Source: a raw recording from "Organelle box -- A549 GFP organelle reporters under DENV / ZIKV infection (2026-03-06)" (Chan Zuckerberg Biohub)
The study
Live A549 human lung adenocarcinoma cells, each well carrying one GFP-tagged organelle marker, were imaged in 3D every 6 h on a spinning-disk confocal, in two uninfected wells, one Dengue-virus well and one Zika-virus well per marker. The collection pairs organelle reporters with label-free phase volumes reconstructed from brightfield; the archive's machine-predicted channels are not shown.

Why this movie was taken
It is one field of uninfected control well B1, for comparison with infected wells and the other control well, A1. Left: GFP-tagged MAP4, a marker for microtubules, as a maximum projection that may not span the cells' whole depth, reduced in size, with fixed contrast and gamma 0.7; the brightest parts can saturate. Right: label-free phase, one plane of the same field. Scale 0.353 µm per pixel. There are only 4 frames, at 0, 6, 12 and 18 h after the first frame, so cells can move, divide or detach unseen between frames. Bleaching, drift and focus are not corrected. Fields of one well may overlap and are not independent replicates. Nobody chose this field for what it shows.

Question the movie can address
How do the number, arrangement and shape of uninfected cells, and their MAP4 signal, compare across the four time points?

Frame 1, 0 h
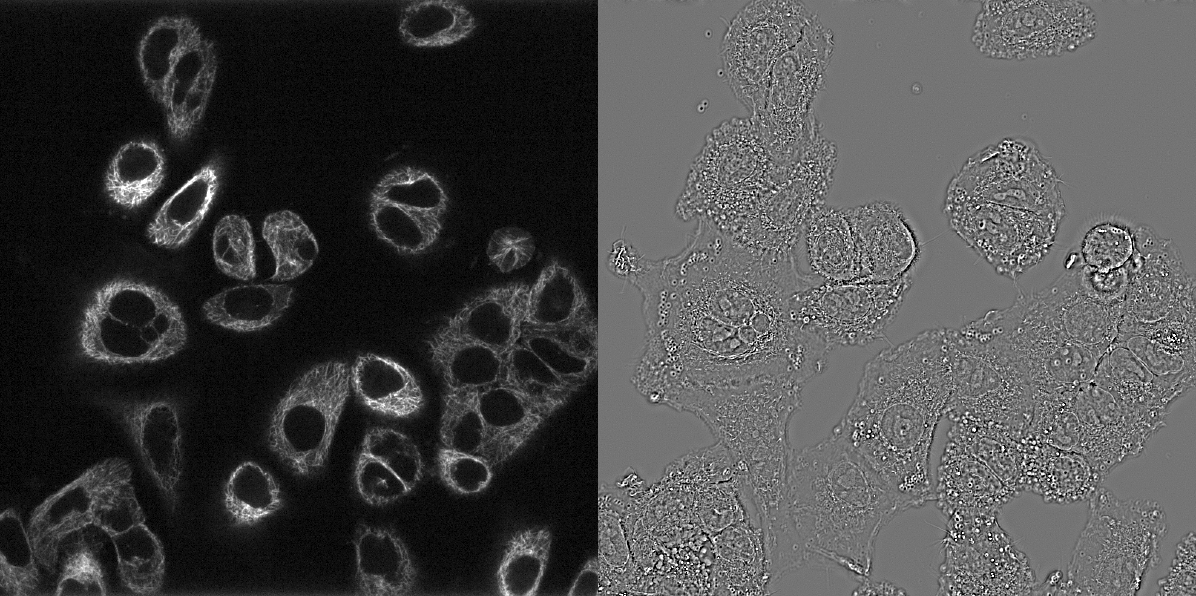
A549 cells are lung adenocarcinoma cells that grow as flat, adherent epithelial islands, and here MAP4-GFP reports their microtubules. MAP4 binds along the microtubule lattice and stabilises it. The network positions organelles and carries vesicle traffic in interphase, then is rebuilt into a spindle at mitosis. This uninfected well shows how much growth, movement and division alone change cells over 18 h, the baseline for judging any effect of Dengue or Zika.

The culture is subconfluent, with a cohesive island, smaller clusters and open substrate left to spread into. Most cells are in interphase: MAP4-decorated filaments weave around nuclei that exclude the marker. The filaments look densest near the nucleus, while phase shows cytoplasm extending well beyond them, so the projection probably misses some thin lamellae. MAP4 signal differs between neighbours, through expression, cell thickness or both.

One rounded cell beside the island, about 17 µm across, has replaced the interphase mesh with long bundles that radiate from its centre almost to its edge. That fits a cell near mitosis, either assembling a spindle or regrowing its array just after division. Phase shows a smaller round body pressed against it, perhaps a sister cell or a bleb. Two compact, closely apposed cells may be recent daughters, though their division was not filmed. One large cell has several nuclear compartments separated by thin MAP4 strands, suggesting a multilobed nucleus or several nuclei, perhaps from an earlier faulty division.

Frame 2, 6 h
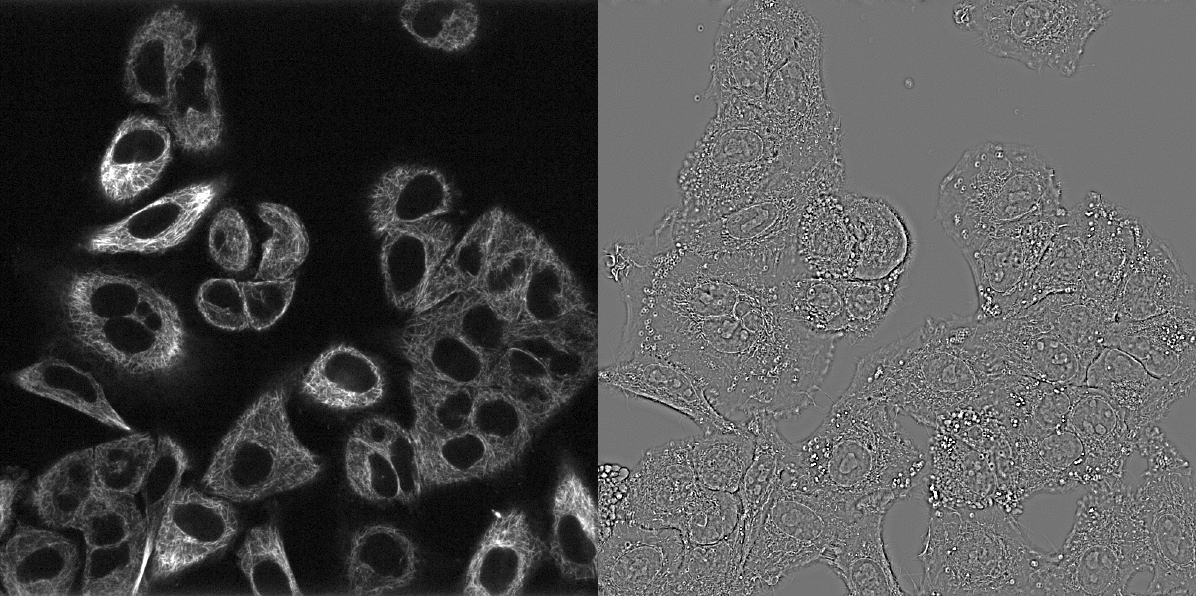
The cells keep growing and spreading: several have flattened, and the island has merged with the isolated pair beside it. That pair has relaxed from a compact, rounded shape into two flatter cells, whose MAP4 networks now abut the island's. Phase confirms the spreading, since cells now cover about 67% of the field, up from 59%, although the wider MAP4 meshes may also reflect a shift in the projected depth. The rounded cell with radiating bundles is gone, and the nearby corner of the island now holds three nuclei where there was one. This fits completed division and re-spreading of two daughters, although detachment or movement could also remove the rounded cell.

Below the compact pair, one cell has probably divided: a single nuclear void has given way to two MAP4-outlined compartments meeting at a straight boundary, and phase shows two nuclei. The compact pair has still not flattened, which weakens my suggestion that they were newborn daughters.

A polygonal cell's microtubules now fan into its corners, and elongated cells align theirs along the long axis, consistent with polarised spreading or migration. The large cell keeps its multiple nuclear compartments, so they are a lasting feature. More cells occupy the lower region, through division, immigration or both.

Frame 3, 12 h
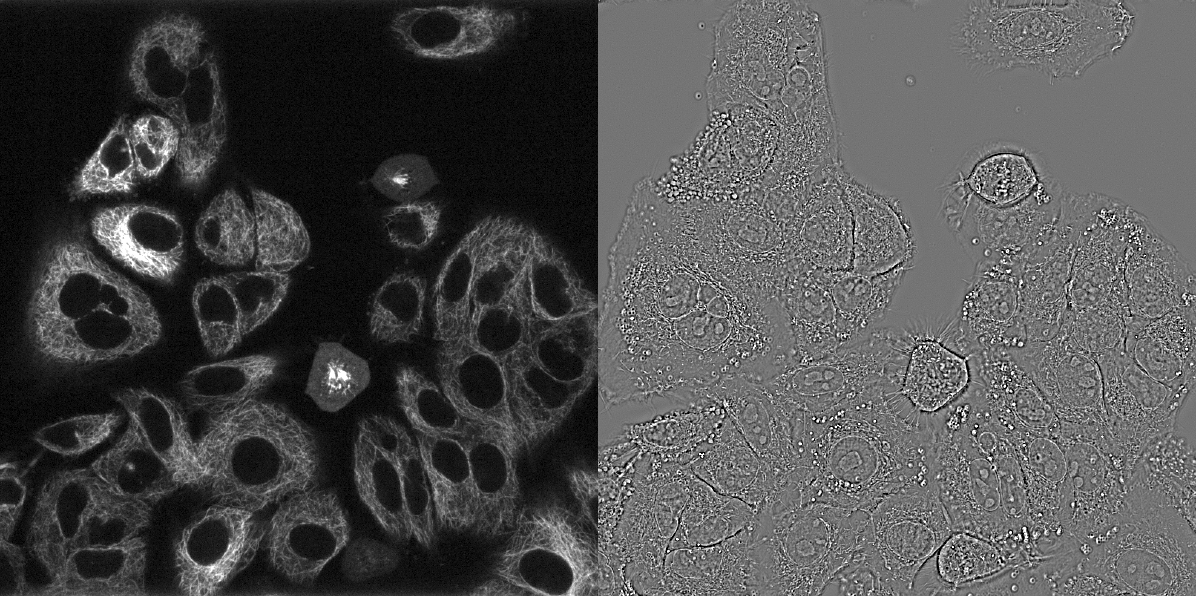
At least two cells are now in mitosis, so this uninfected population is still cycling. Both have rounded up, with retraction fibres still anchoring the more central one. Their interphase mesh and MAP4-free nuclear void have given way to a bright central spindle in a diffuse haze of MAP4. Nuclear envelope breakdown lets MAP4 fill the former nuclear space. In other cells, mitotic phosphorylation by Cdk1 (p34cdc2) weakens MAP4's grip on microtubules [PMC7479186], which may add to the haze. Phase shows a dense band across the upper one, probably its metaphase plate. A third rounded cell near the bottom has only faint, diffuse MAP4; it may be mitotic with its spindle outside the projection.

The bright oval cell at upper left has probably divided, replaced by two smaller, similarly bright neighbours. The compact pair has only partly spread. One member's MAP4 footprint has grown by about a third and the other's barely, and their meshes meet along a straight border. The second still has a steep free edge in phase, and microtubules cover its nucleus, so it remains domed. The multi-compartment cell keeps its nuclear pattern while its microtubule mesh spreads wider. In the lower half of the field, spreading cells have filled most of the open substrate, covering about 94% of it.

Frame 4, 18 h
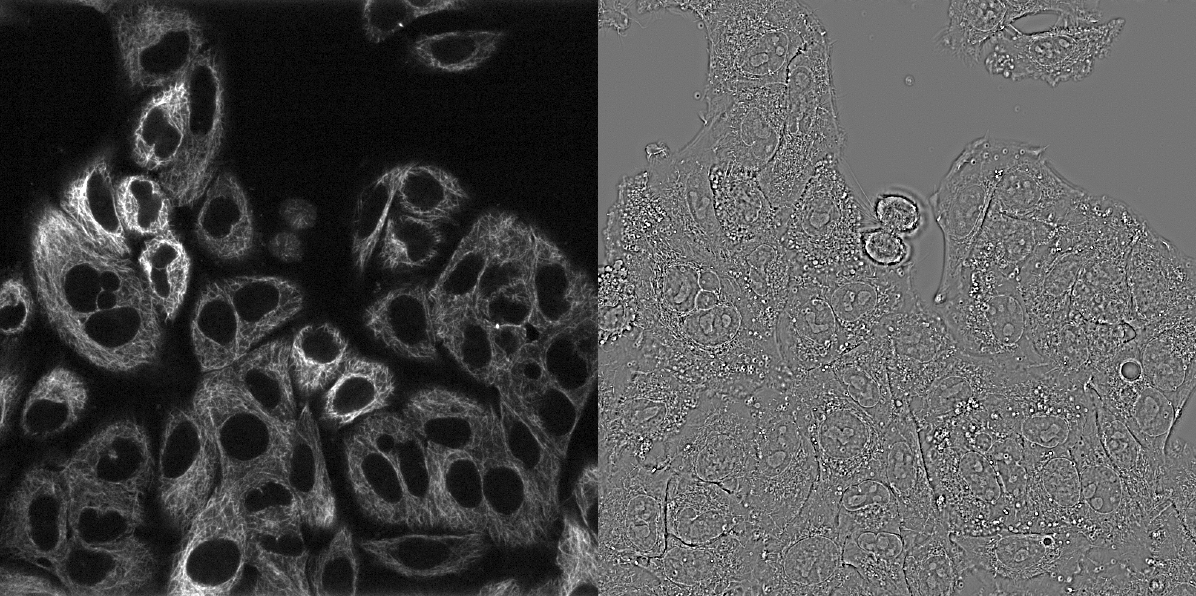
The mitoses caught at 12 h have probably finished. The central spindle-bearing cell is replaced by two adjacent bright cells with rebuilt filament meshes around MAP4-free nuclei. Where the upper one rounded up beside a neighbour, three flattened interphase cells now lie, consistent with two daughters plus that neighbour. Two flat interphase cells flank the place of the faint rounded cell near the bottom, so it may have divided too.

One member of the former compact pair has probably divided: two small, touching round cells lie at its place, perhaps daughters just past cytokinesis. Their MAP4 is faint, probably because much of their height lies outside the projection. A549 populations double in about 24 h [PMC7781920], so a division this soon weakens the idea that the pair were newborn at 0 h. Two further divisions are likely. The lone cell at the upper edge has become two joined by a narrow bridge, and two nuclei in the island lie across a straight MAP4-lined border. Each site carries a bright MAP4 dot, consistent with the microtubule-rich midbody left by cytokinesis, although immigration could explain the edge pair.

Among the bright cells at upper left, three have become four, so another division is likely; two of them have similarly lobed nuclei. The multi-compartment cell persists with two large and two small compartments, the small ones perhaps micronuclei, while its microtubules form long parallel arrays along its outer edge. Spreading and division have closed nearly all the remaining lower gaps: this uninfected population grows denser while its interphase networks persist.

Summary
These uninfected A549 cells kept cycling and spreading for 18 h, repeatedly dismantling and rebuilding the microtubules that MAP4 decorates. Interphase cells carry a mesh around MAP4-free nuclei. For mitosis they round up and replace it with a spindle, then their daughters flatten and re-form the mesh.

At 0 h the culture was subconfluent, with one rounded cell carrying a radial microtubule array, close to mitosis on one side or the other. By 6 h it was gone from its place, probably as two flat daughters, the island had joined a neighbouring pair, and a cell below the compact pair had probably divided. At 12 h at least two cells were in mitosis, their spindles set in diffuse MAP4, and one bright upper-left cell had probably become two. By 18 h flat interphase cells occupied both mitotic sites, two small round cells, probably new daughters, had replaced one member of the compact pair, and midbody-like MAP4 dots marked two more probable divisions. Spreading closed nearly all lower gaps, although the upper substrate stayed open. No division was filmed from start to finish.

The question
The movie answers it partly. Cell number rose, by marked nuclei and rounded cells, from about 34 at 0 h to 40, 43 and 54 at the later times. Entry across the field edges and overlapping outlines make that approximate to a few cells, and it is not a division rate. Cells covered about 59, 67, 73 and 78% of the field in phase, so they became more spread and more closely packed. Interphase MAP4 meshes persisted in every frame, and spindles are clearest at 12 h. Mean MAP4 brightness over the labelled area changed by less than about 10%, far less than between neighbours. The visible mesh covered more of each cell after 0 h, but two other control fields, one from this well and one from A1, show a similar step, so a shared change in spreading or in the projected depth could explain it. Bleaching, focus and limited depth still prevent firm intensity comparison. One field cannot represent the well, establish differences from A1, or reveal any viral effect.

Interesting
1. The large multi-compartment cell kept its nuclear pattern in all four frames and was not seen dividing. It may be polyploid after failed cytokinesis or mis-segregation, with micronuclei. The persistence is clear but the cause is uncertain. DNA and lamin labels, with frequent imaging, would test this.

2. MAP4 level may be inherited. The bright cell near the centre at 6 h probably became the spindle-bearing cell at 12 h and the bright pair at 18 h, and the bright upper-left cells stayed clustered as their number grew. Confidence is moderate, since lineages are inferred and thickness affects brightness. Lineage tracking with volume-integrated GFP would test it.

3. Some bright upper-left cells have lobed nuclei at 12 and 18 h. These could be nuclei still re-forming after mitosis, segregation errors, or an effect of excess MAP4 on the microtubules pressing on the nucleus. Dimmer cells lower in the field also have notched or bilobed nuclei at 18 h, so high MAP4 is not required. Confidence in any one cause is low. A DNA label imaged every few minutes would separate the first two, and comparing nuclear shape across expression levels and in untagged cells would test the third.

